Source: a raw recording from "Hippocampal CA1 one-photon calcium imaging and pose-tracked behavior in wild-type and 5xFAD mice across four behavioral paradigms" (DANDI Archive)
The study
The collection (201 sessions, 47 mice) was made for asking how hippocampal CA1 cells represent place, movement, objects and context across days, genotypes and drug treatments. Mice explored open fields or did a contextual fear task.

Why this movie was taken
It is one of many recordings, not chosen for its content. A freely moving wild-type female, 6 months old, explores a 44 x 44 cm arena with four fixed objects, day 2 of 4. No drug or imposed stimulus is listed. Dorsal CA1 is filmed by one-photon miniscope through a GRIN lens; GCaMP6s brightens as calcium rises in active neurons. Left: fluorescence, fixed contrast. Right: local dF/F above each pixel's 30th percentile, diffuse background removed, black 0 to white +29.3%; field-wide changes show only on the left. The clip is 59.43 s from 78 s into the session, 178 frames about 0.34 s apart, each averaging 10 motion-corrected frames, so fast events are blurred. Pixels 2.12 µm; lossy compression leaves blocky texture. The animal is not shown. Scored behaviour: mostly by the wall until 20 s, then in a corner; rearing 45.0-47.8, 48.2-48.7, 58.1-59.4 s; 2 s mean speeds 1-8 cm/s, highest at 14-16 s; no object visits listed.

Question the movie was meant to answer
Where and when does CA1 calcium fluorescence change, and does any change relate to movement, position or rearing?

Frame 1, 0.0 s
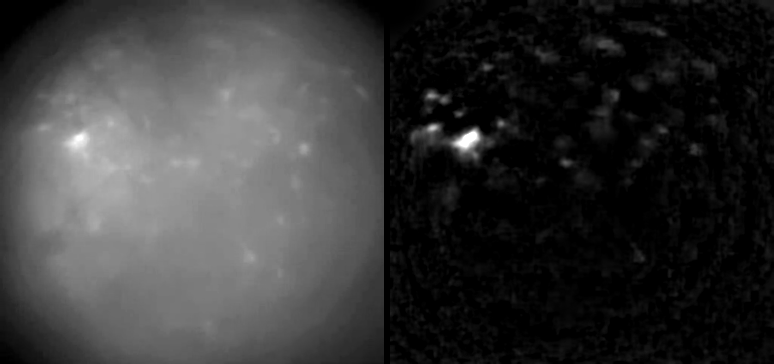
Dorsal CA1 pyramidal cells lie packed in a thin layer beneath the GRIN lens, where they combine input from CA3 and entorhinal cortex under the control of local interneurons. In other work, many of these cells fire as place cells, in bursts when the animal crosses a preferred location, so only a sparse subset is active at any moment. Spikes open voltage-gated calcium channels, and GCaMP6s brightens as it binds the calcium, then fades over a second or more, so each glow is a lagging record of recent firing. The recording asks which cells become active as this mouse moves along the wall, settles in a corner and rears.

CA1 is already in such a sparse state. One cell, or a tight cluster, near the lens edge is strongly active, standing well above its own baseline in dF/F, with a few weaker neighbours beside it. Faint activity is scattered through the adjoining half of the field, while the other half is nearly silent. Several somata that look bright in raw fluorescence barely register in dF/F, so they probably have high resting indicator or steady calcium rather than a current transient. The diffuse haze is probably out-of-focus neuropil and cells. The mouse is near the wall, but one frame cannot link this firing to place.

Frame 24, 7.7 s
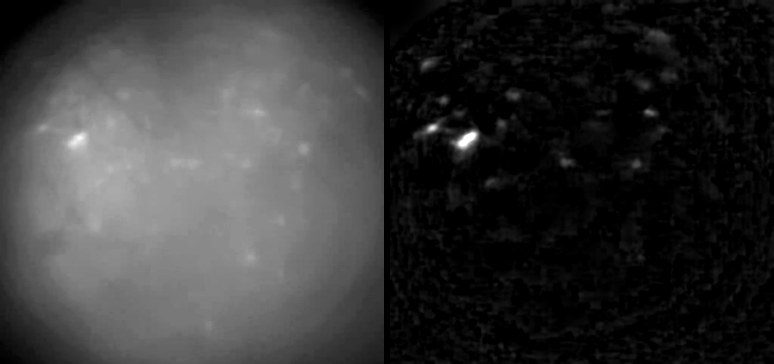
CA1 keeps two neighbouring sources active here while others around them take brief turns. The dominant source near the lens edge, one cell or a tight cluster, stays far above baseline throughout. It dips by about a quarter around 4 s and is back at its starting level by 6.4 s. A weaker cell between it and the lens edge also persists, strongest near 5.4 s. Nearly 8 s is long for the decay of one GCaMP6s transient, so both are probably firing repeatedly. Because dF/F is measured against each pixel's 30th percentile, the dominant source must be dimmer elsewhere in the clip, which argues against a permanently bright cell.

Other cells rise and fade over seconds, as expected for short bursts. A mid-field soma peaks near 1 s, one across the field comes on by 4 s and then weakens, and a softer, probably deeper source below the dominant cell swells by 5–6.4 s, then declines. The opposite half stays nearly silent. The mouse is almost still, averaging 1 cm/s by the wall until 7.4 s, so it is not crossing a place field at any pace. CA1 place cells can keep coding location during immobility [PMC13400744], so cells whose field the mouse is sitting in could fire this long, but so could interneurons or state-driven cells.

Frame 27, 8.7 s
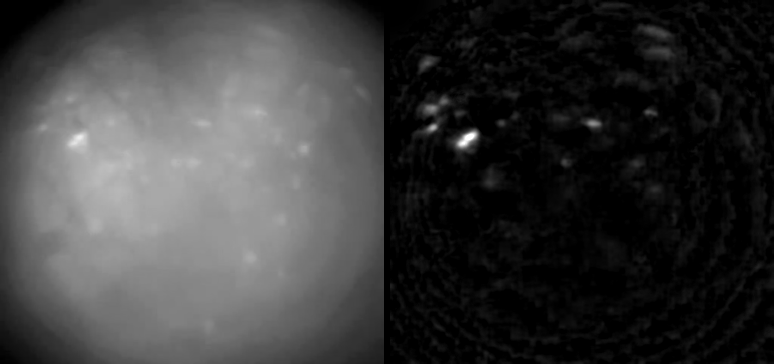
A new CA1 cell joins the active set as others drop out, so the population is turning over within a second. This mid-field cell is barely visible at 7.7 s, then climbs at 8.1, 8.4 and 8.7 s in both raw fluorescence and dF/F, without yet peaking. A climb over about a second fits a burst or continued spiking, with calcium entering faster than it is cleared and GCaMP6s adding its own slow rise.

Meanwhile, a small source beyond the dominant cell and another across the field fade, probably because their firing has stopped. The dominant cell is still far above baseline but has started to dim, losing about a fifth of its contrast in this second, and its weaker companion fades with it, while sources just above them strengthen. These opposite changes are cell-specific. They ride on a shared raw rise of about 7% over the same second. The mouse has been in a corner since 7.4 s and starts to move a little faster, averaging 3 cm/s from 8 s against 1 cm/s before. The new cell may be entering its place field and the persistent ones leaving theirs, or both may follow the change from near-stillness to movement; one transition cannot show which.

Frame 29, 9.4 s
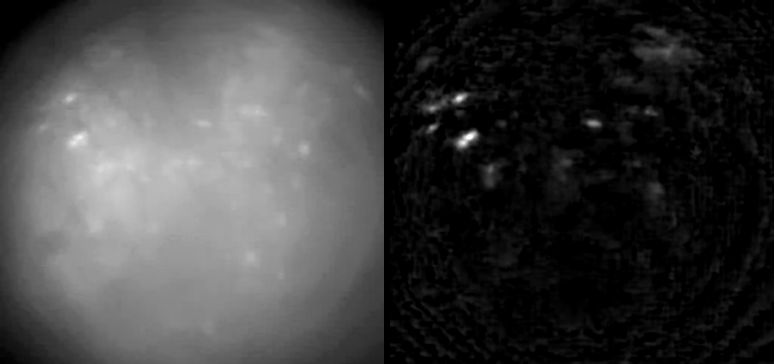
CA1 now shows a broad, diffuse rise in fluorescence on top of its turnover of single cells. Raw signal, already rising from about 8 s, is roughly 15% above its 7.7 s level by 9.4 s. It climbs over almost the whole field, including the half with few active cells. In dF/F, soft patches wider than a soma strengthen below the dominant cell, in mid-field and further across. Neuropil and out-of-focus cells taking up calcium together, perhaps from shared CA3 or entorhinal drive, is the likeliest cause, but so even a rise leaves blood flow or a light change possible.

A separate cell just above the dominant one switches on sharply, faint at 8.7 s and bright by 9.4 s in both views. This looks like a fresh burst. The mid-field cell that was climbing has levelled off. The dominant cell has lost about a third of its contrast since 7.7 s and its companion is nearly half as bright, so firing in both is probably slowing. The broad rise does have a behavioural neighbour: the mouse entered a corner at 7.4 s and its mean speed went from 1 to 3 cm/s at about 8 s, so the end of near-stillness could be driving it.

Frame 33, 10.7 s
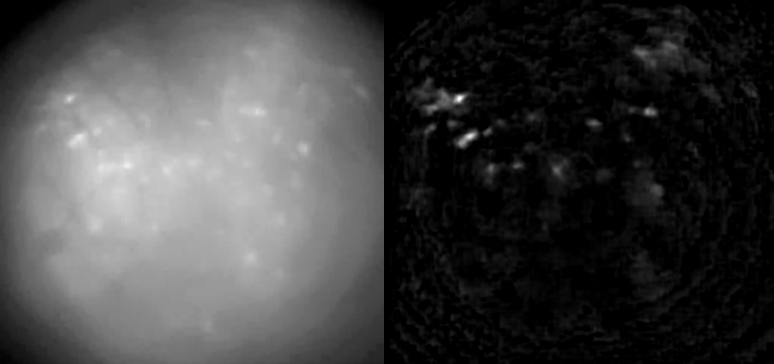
CA1 activity is spreading to more cells while the broad rise in fluorescence continues, reaching about 20% above its 7.7 s level. Several compact sources come up by 10.1 s: one below the dominant cell, and a mid-field core emerging from a soft patch and then blurring again by 10.7 s. Another cell across the field strengthens at 10.4–10.7 s, and a small one appears right beside the dominant cell. Such near-together onsets could reflect shared excitatory drive. A small focus change may also be revealing some of them.

Focus alone does not easily explain the opposite changes: the dominant cell loses about a third of its dF/F between 9.4 and 10.7 s, and the mid-field cell that climbed earlier declines, probably because both are firing less. The cell above the dominant one stays bright while a diffuse glow spreads beside it, probably neuropil or deeper cells. The mouse leaves the corner at 10.4 s and averages 3 cm/s, so this build-up goes with modest movement well before the fastest running at 14–16 s; one such sequence cannot show that they are linked.

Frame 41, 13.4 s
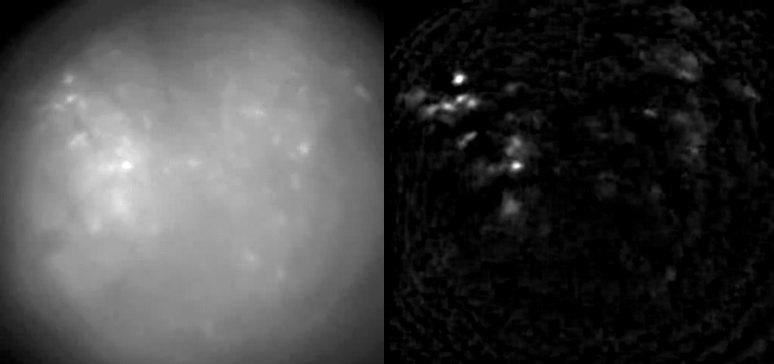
CA1 activity is shifting to a new set of cells, mostly on the dominant cell's side of the field. The dominant cell sinks steadily from 10.7 s to a weak remnant by 13.4 s, so its firing has probably slowed or stopped, leaving GCaMP6s to decay. Beyond the group above it, a previously silent cell appears faintly at 11.8 s, climbs through 12.4 s and stays bright. This suggests a fresh burst followed by continued firing or slow indicator decay. Within that group, the strongest signal passes between closely packed sources.

In mid-field, a soft glow swells by 11.8 s and persists, probably from deeper cells or neuropil. A weak compact soma beside it then brightens sharply between 12.4 and 13.1 s, together with a diffuse patch next to it, perhaps through shared input. Several sources across the field fade. Raw haze peaks near 11.8 s and slips by about 7% by 13.4 s across nearly the whole field, yet stays well above its level before 8 s. Mean speed is rising at this point, to 5 cm/s at 12–14 s, so the shared signal does not simply track speed. The mouse has moved back along the wall since 11.2 s, and this handover fits changing place-cell membership, but position was not tested here.

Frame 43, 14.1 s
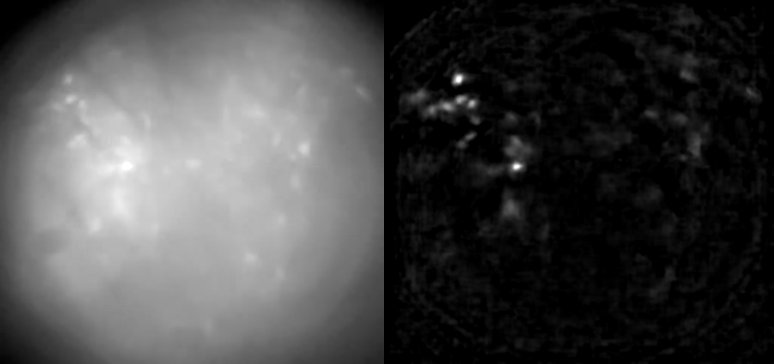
CA1 keeps the same active cells while diffuse fluorescence rises around them. The cell beyond the group, the group itself and the mid-field soma all stay bright in dF/F, so they are probably still firing or only slowly clearing calcium. Within the group, a small source at its mid-field end becomes clearer by 14.1 s, while the patch far across the field fades.

Between 13.8 and 14.1 s, raw haze lifts over much of the field with little matching rise in dF/F, as expected for a widely shared signal that background subtraction removes. Neuropil and out-of-focus cells may be taking up calcium together, since locomotion is known to increase theta-related input to CA1. The timing fits the start of the fastest movement, at 14–16 s. However, somata across the field also soften and the glow below the mid-field cell stretches, so brain motion or a focus shift could contribute. One coincidence cannot separate these causes.

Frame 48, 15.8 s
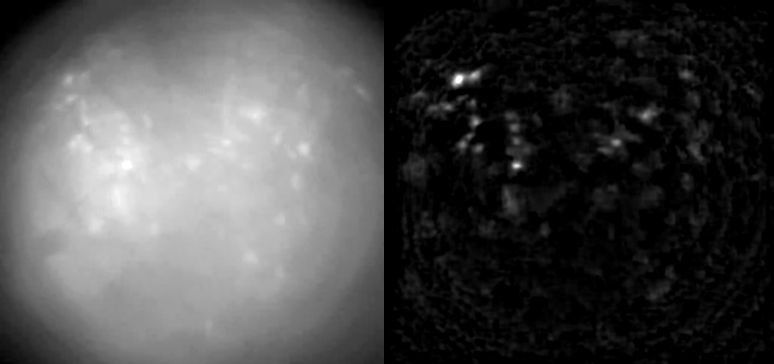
CA1's widely shared fluorescence keeps climbing through the fastest running, while the active set spreads across the field. Raw haze rises almost steadily from 14.1 to 15.8 s, so the lift seen at 14.1 s was not a single-frame flicker. Sustained running-related input to neuropil and out-of-focus cells fits this, and the run averages 8 cm/s, ending in a corner at 15.0–15.9 s. However, haze had been raised ever since the mouse began moving at about 8 s, with only a partial dip in between, and blood-flow or focus changes could also contribute.

Individual cells again take turns. The cell beyond the group stays bright, and an elongated source beside it emerges at 15.1 s and strengthens by 15.4 s, probably a neighbouring cell or a dendrite. Within the group, the row nearest that cell fades as sources on its mid-field side strengthen. Across the field, a faint patch at 14.8 s gains a compact core by 15.4 s, suggesting a new burst.

The mid-field soma persists, but the soft patch above it resolves into a column of small sources. Because raw somata sharpen too, a focus shift probably explains part of that change.

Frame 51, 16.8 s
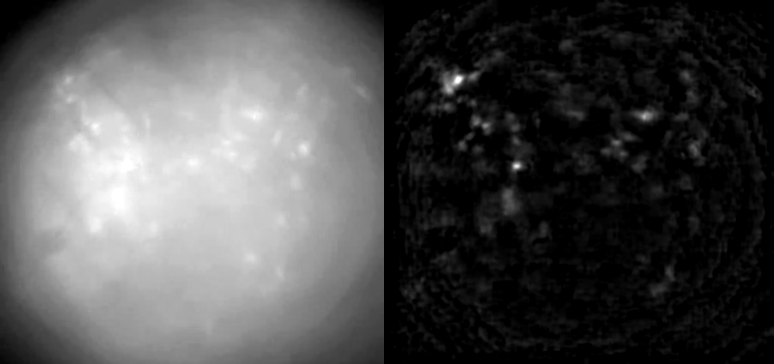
CA1's shared fluorescence outlasts the fastest running, which ended at 16 s, while individual cells keep swapping. Raw haze rises a little further by 16.5–16.8 s, most clearly around mid-field on the dominant cell's side. Slow GCaMP6s decay could prolong a running-related signal, but a continued rise suggests ongoing input or a non-neural contribution such as blood flow, so speed alone does not explain it.

The cell beyond the group stays bright as its elongated neighbour fades. On its opposite flank a broader glow appears, hinted at by 16.1 s and clear by 16.5 s, probably another cell or nearby processes taking up calcium. Within the group, a compact soma is faint at 16.5 s and distinct in both views by 16.8 s, which fits a new burst, while its neighbours weaken. Across the field, one cell strengthens by 16.5 s and holds as the source beside it dims. These opposing changes argue against focus alone. The mid-field soma persists, so its firing is probably continuing, while the column above it softens.

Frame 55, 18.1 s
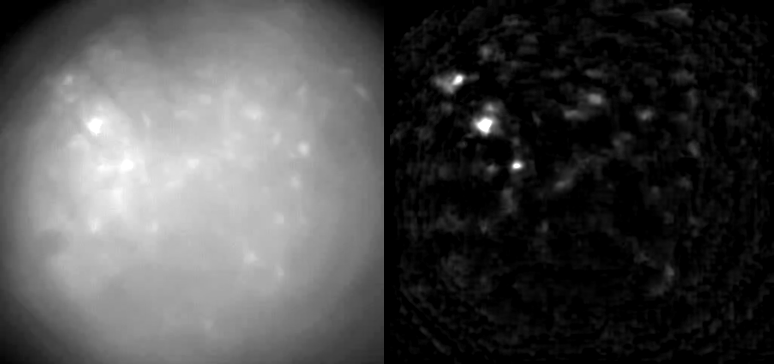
One CA1 cell now dominates the population while the shared signal stops rising. The compact soma in the group that emerged by 16.8 s strengthens at 17.1 s, climbs steeply by 17.5 s and is at the display's brightness ceiling by 18.1 s, with its glow still spreading. A rise over about a second suggests a strong burst with continued firing; the ceiling hides whether its peak has been reached. Its weaker neighbours fade, which may partly reflect background subtraction around so bright a cell; a source just above it strengthens.

The cell beyond the group and the mid-field soma stay active, while two soft sources further across the field come up from 17.1 s and the cell past them weakens. A faint diagonal band, perhaps neuropil or deeper processes, appears from 17.5 s.

Raw haze holds near its maximum until 17.8 s and is only about 4% lower by 18.1 s, 2 s after the fastest running ended. That fits delayed decay of a running-related signal, but blood flow or focus could contribute. The mouse is by the wall, so a place field could explain the burst, but this is untested.

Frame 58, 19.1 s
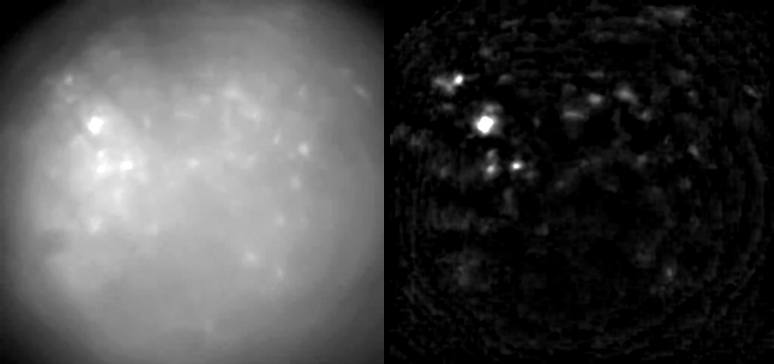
CA1's strongest cell keeps building while a neighbouring pair joins it, so activity is concentrating on a few cells. The compact soma in the group spreads wider until 18.8 s and then holds. Its centre is at the display's ceiling in both views, so only this spread can be judged. Growth for two seconds after onset makes continued firing more likely than one short burst, though GCaMP6s clears slowly.

Beside the mid-field soma, on the lens-edge side, a faint source strengthens at 18.5 s and is distinct by 18.8 s, with a weaker one just above it. They may be two cells sharing input, or one cell and its process. The mid-field soma stays active, so this is recruitment rather than replacement.

Further across the field, a soft source appears by 18.8 s and strengthens by 19.1 s, while the diagonal band fades as raw haze eases further, consistent with its neuropil or deep-process origin. The mouse has been back by the wall since 15.9 s, after two brief corner visits, so being in a corner cannot explain these onsets.

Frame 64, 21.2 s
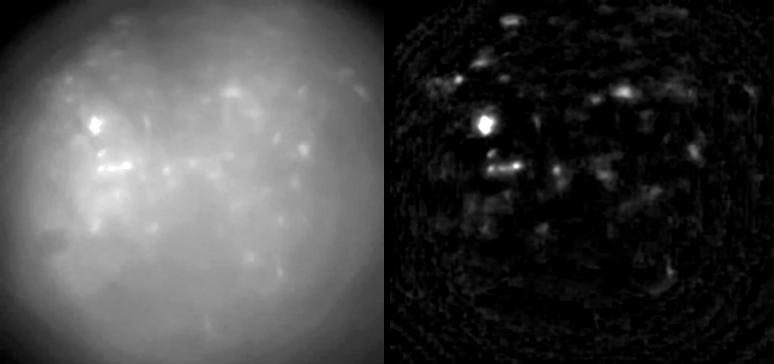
CA1 keeps its strongest cell active while adding new sources as the mouse enters a corner at 20 s, its third scored corner visit in the clip. The compact soma in the group stays at the display's ceiling throughout and its spread hardly changes, so its level is steady as far as can be judged. This makes continued firing still more likely and shows that its activity spans the change in scored position.

Across the field, a soft source strengthens from 19.5 s, peaks around 20.1–20.5 s and then eases, like a burst followed by slow decay, while the cell beyond the group dims. The gap between the mid-field soma and its lens-edge neighbour fills from 20.5 s in both views; an intervening cell or process may be taking up calcium. Further into mid-field, soft patches swell by 20.5 s, and one gains a compact core by 20.8 s. Raw somata also look crisper, as haze falls, so lower background or focus may contribute.

Some onsets precede the corner and others follow it, and which corner each visit was in is not given, so this arrival cannot establish place coding.

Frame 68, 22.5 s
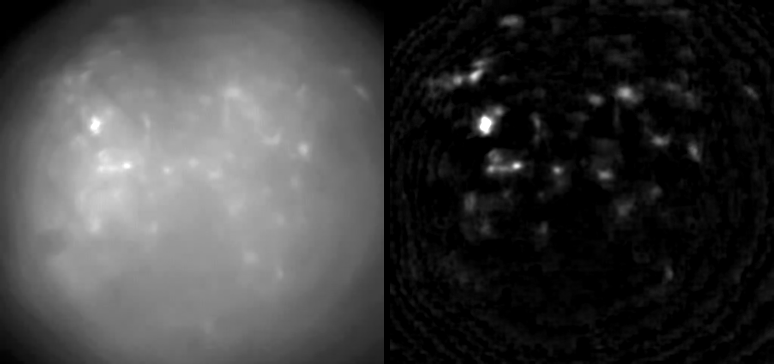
CA1 recruits several cells within about half a second, about two seconds after the mouse enters the corner, while its strongest cell begins to fade. That soma is still at or near the display's ceiling, but its glow shrinks by about a fifth between 21.2 and 22.5 s, so its firing is probably easing, though sharper focus could narrow it too. Toward the lens edge beyond that cell, a compact source absent at 21.5 s is bright by 22.2 s and holds at 22.5 s as the soft source next to it weakens, suggesting a fresh burst in a neighbouring cell. A shoulder on the strongest cell's flank is hinted at by 22.2 s and becomes a separate source by 22.5 s, so it is probably a second cell. Above the lens-edge end of the bridged mid-field pair, a small spot broadens into a dim, soma-sized glow, and another source appears across the field.

These close onsets could reflect shared excitatory input. However, raw haze eases and soft halos shrink around mid-field cores by 22.5 s, so focus or lower background probably helps reveal some sources, though hardly the abrupt lens-edge onset. The corner may contribute, but without knowing whether the earlier corner visits were to the same corner, this one cannot test it.

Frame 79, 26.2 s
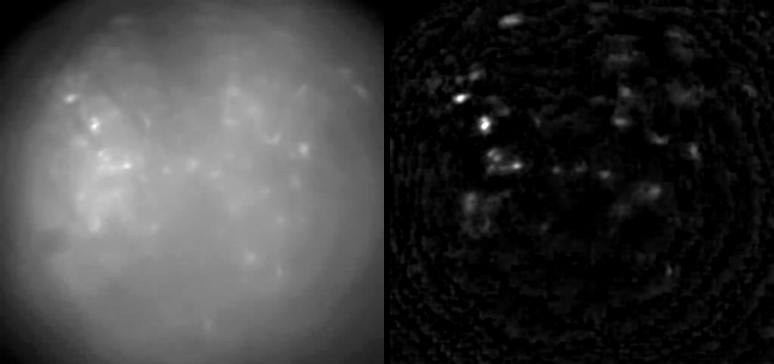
CA1's long-lasting strongest cell winds down as a neighbouring cell fires. The strongest soma's bright area shrinks by more than half between 22.5 and 26.2 s, yet its centre is still bright at 26.2 s. A decline this slow suggests tapering firing more than an abrupt stop. Closer to the lens edge, another cell is absent at 23.8 s, appears at 24.2 s, is very bright by 24.8 s in both views and eases by 26.2 s, as expected for a strong burst. It lies at the spot that flared above the early dominant cell at 9.4 s, with the same outline, so it is probably the same cell firing again. The source that flared at 22.2 s decays meanwhile, so it was probably a shorter burst. The weak source on the strongest cell's flank swells into a curved glow around 24.2–24.8 s, then fades, perhaps a third cell or processes.

The bridged mid-field pair becomes dimmer and more patchy. Across the field, a source comes on by 23.2 s and persists as the one above it weakens. The mouse remains in a corner, so position alone does not readily explain this turnover. If the re-firing cell is one cell, it also fired during the first corner visit, but it stayed on after the mouse left that corner.

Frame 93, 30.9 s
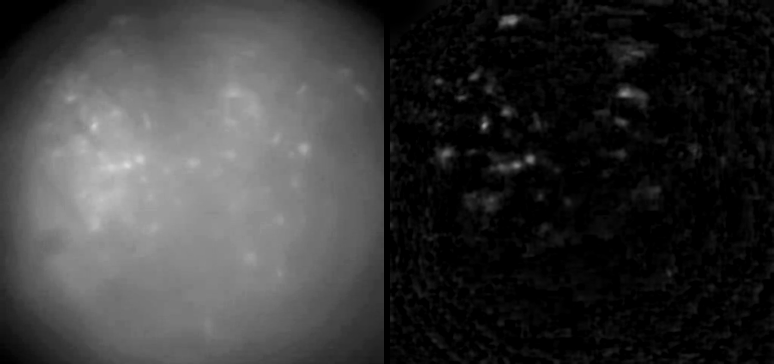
CA1 lets its two strongest cells wind down and hands activity to weaker, more scattered ones while the mouse stays in its corner. The long-active soma dims steadily, halving between about 26 and 30 s, and is a small remnant by 30.9 s, about 14 s after it emerged. The cell nearer the lens edge fades from 26.5 s, rebounds briefly at 27.9 s, and is almost gone by 30.9 s. A halving time of about 4 s is slow for the decay of one GCaMP6s transient, and the rebound points to renewed spikes, so firing in both probably tapered off rather than stopping abruptly.

New sources come on late. Beside the persistent mid-field soma, on the side away from the lens edge, a compact source appears by 30.2 s and is distinct in both views by 30.9 s, suggesting a neighbour's burst. Another appears toward the lens edge by 29.5–30.2 s, and a weak one across the field builds from 28.5 s, while the row of small mid-field sources fades. A corner-wide place signal alone would not predict this turnover, but small movements, heading or internal state could contribute.

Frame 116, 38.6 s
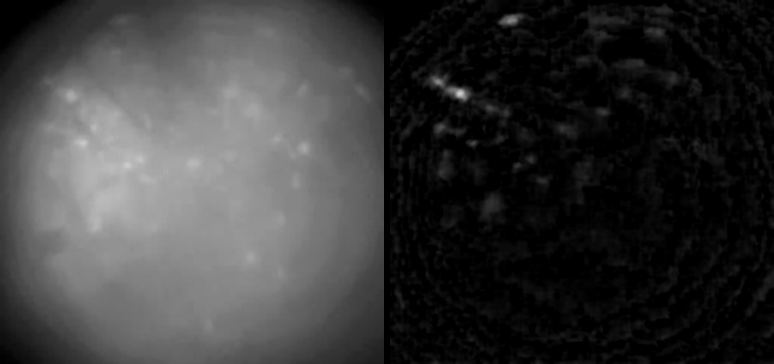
CA1 reactivates one earlier cell alongside a scattered set of others during the corner stay, then most of them quieten. Beyond the long-active soma's group, a compact cell, quiet at 32.2 s, is bright by 33.6 s in both views, peaks at 33.9 s and dims through 37.3 s, as expected for a burst followed by calcium clearance. It sits, within a soma's width, where a cell fired at 9.4 and 24.2 s, so it is probably that cell's third active period. By 33.6–33.9 s a mid-field cell also comes up and another nearer the lens edge strengthens beside a broad, probably deeper glow; all three then weaken. These near-together onsets could reflect shared input. The bridged mid-field row fades slowly, probably as firing there tapers off.

At 38.6 s the compact cell brightens again, now as part of a line with a second source toward the lens edge and a faint tail toward mid-field. Renewed firing spreading into a neighbour or dendrite is possible. The field as a whole shifts by less than 1 µm, so sideways motion is unlikely, but raw somata blur slightly and the line runs beside a dark, vessel-like band, so a focus or vessel change could contribute. No scored rearing occurs here, so rearing cannot explain these onsets.

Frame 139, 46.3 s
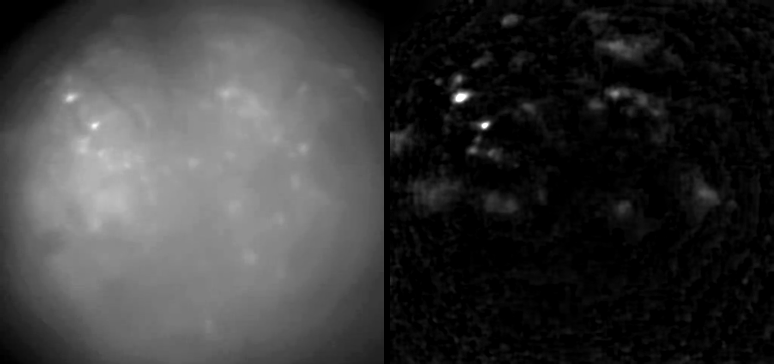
CA1 concentrates its activity in two cells that have led before, both active ahead of the rear that starts at 45.0 s. The compact cell in the line weakens at 40.0 s, is very bright by 41.3 s in both views, dips around 45.0 s and is back to full brightness by 45.7 s. That recovery suggests renewed firing rather than one decaying transient, and it falls within 0.7 s of the rear's start. Its isolated, rounded signal argues for real somatic firing, though a separate streak closer to the lens edge at 40.0 s could be a process or a vessel edge.

The second source, on its mid-field side, is faint at 41.6–42.3 s, bright by 43.6 s and still active at 46.3 s. It lies exactly where the long-active soma fired at 17–30 s, so this is most likely that soma active again, more weakly. A third earlier cell, the one beyond the group that fired from 12 to 21 s, returns about a second into the rear.

Broad patches, probably deeper cells or neuropil, appear by 43.6 s and are more widespread by 45.0–46.3 s. Rearing cannot have started the earlier onsets; preparatory movement or attention might contribute. It may have helped the rebound and the returning cell, but one rear cannot settle that.

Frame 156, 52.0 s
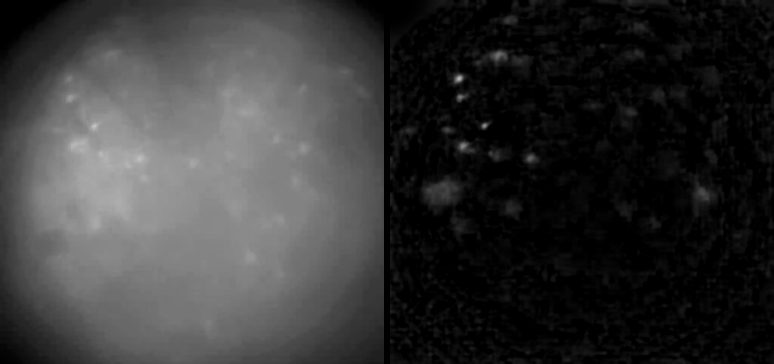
CA1 winds down its two leading cells and passes activity to weaker neighbours across and beyond the rears. The compact cell and its mid-field neighbour are already dimming by 47.3 s, before the first rear ends at 47.8 s, and fade gradually to modest remnants by 52.0 s. Firing probably tapered off over several seconds, with no abrupt drop when rearing stopped.

Other cells take over in sequence. A soma below the pair, on the flank of the spot that dominated the first 10 s, strengthens by 50.0 s, then eases. The cell beside the compact one that had returned during the first rear sags by 49 s, then fires again at 50.4–50.7 s and outshines its neighbour from then on. It had been active earlier by the wall, so it is not tied to one place or to rearing. A softer source beyond them is up by 51.0 s, and a mid-field cell by 52.0 s.

Nearer the lens edge, an elongated signal rises at 47.3–48.3 s and fades after 49.4 s. It overlaps the rears, but could be a process or a vessel-related change. Most broad patches also fade by 51.0 s, consistent with waning shared input after rearing, though one near the lens edge and one across the field persist and focus could contribute.

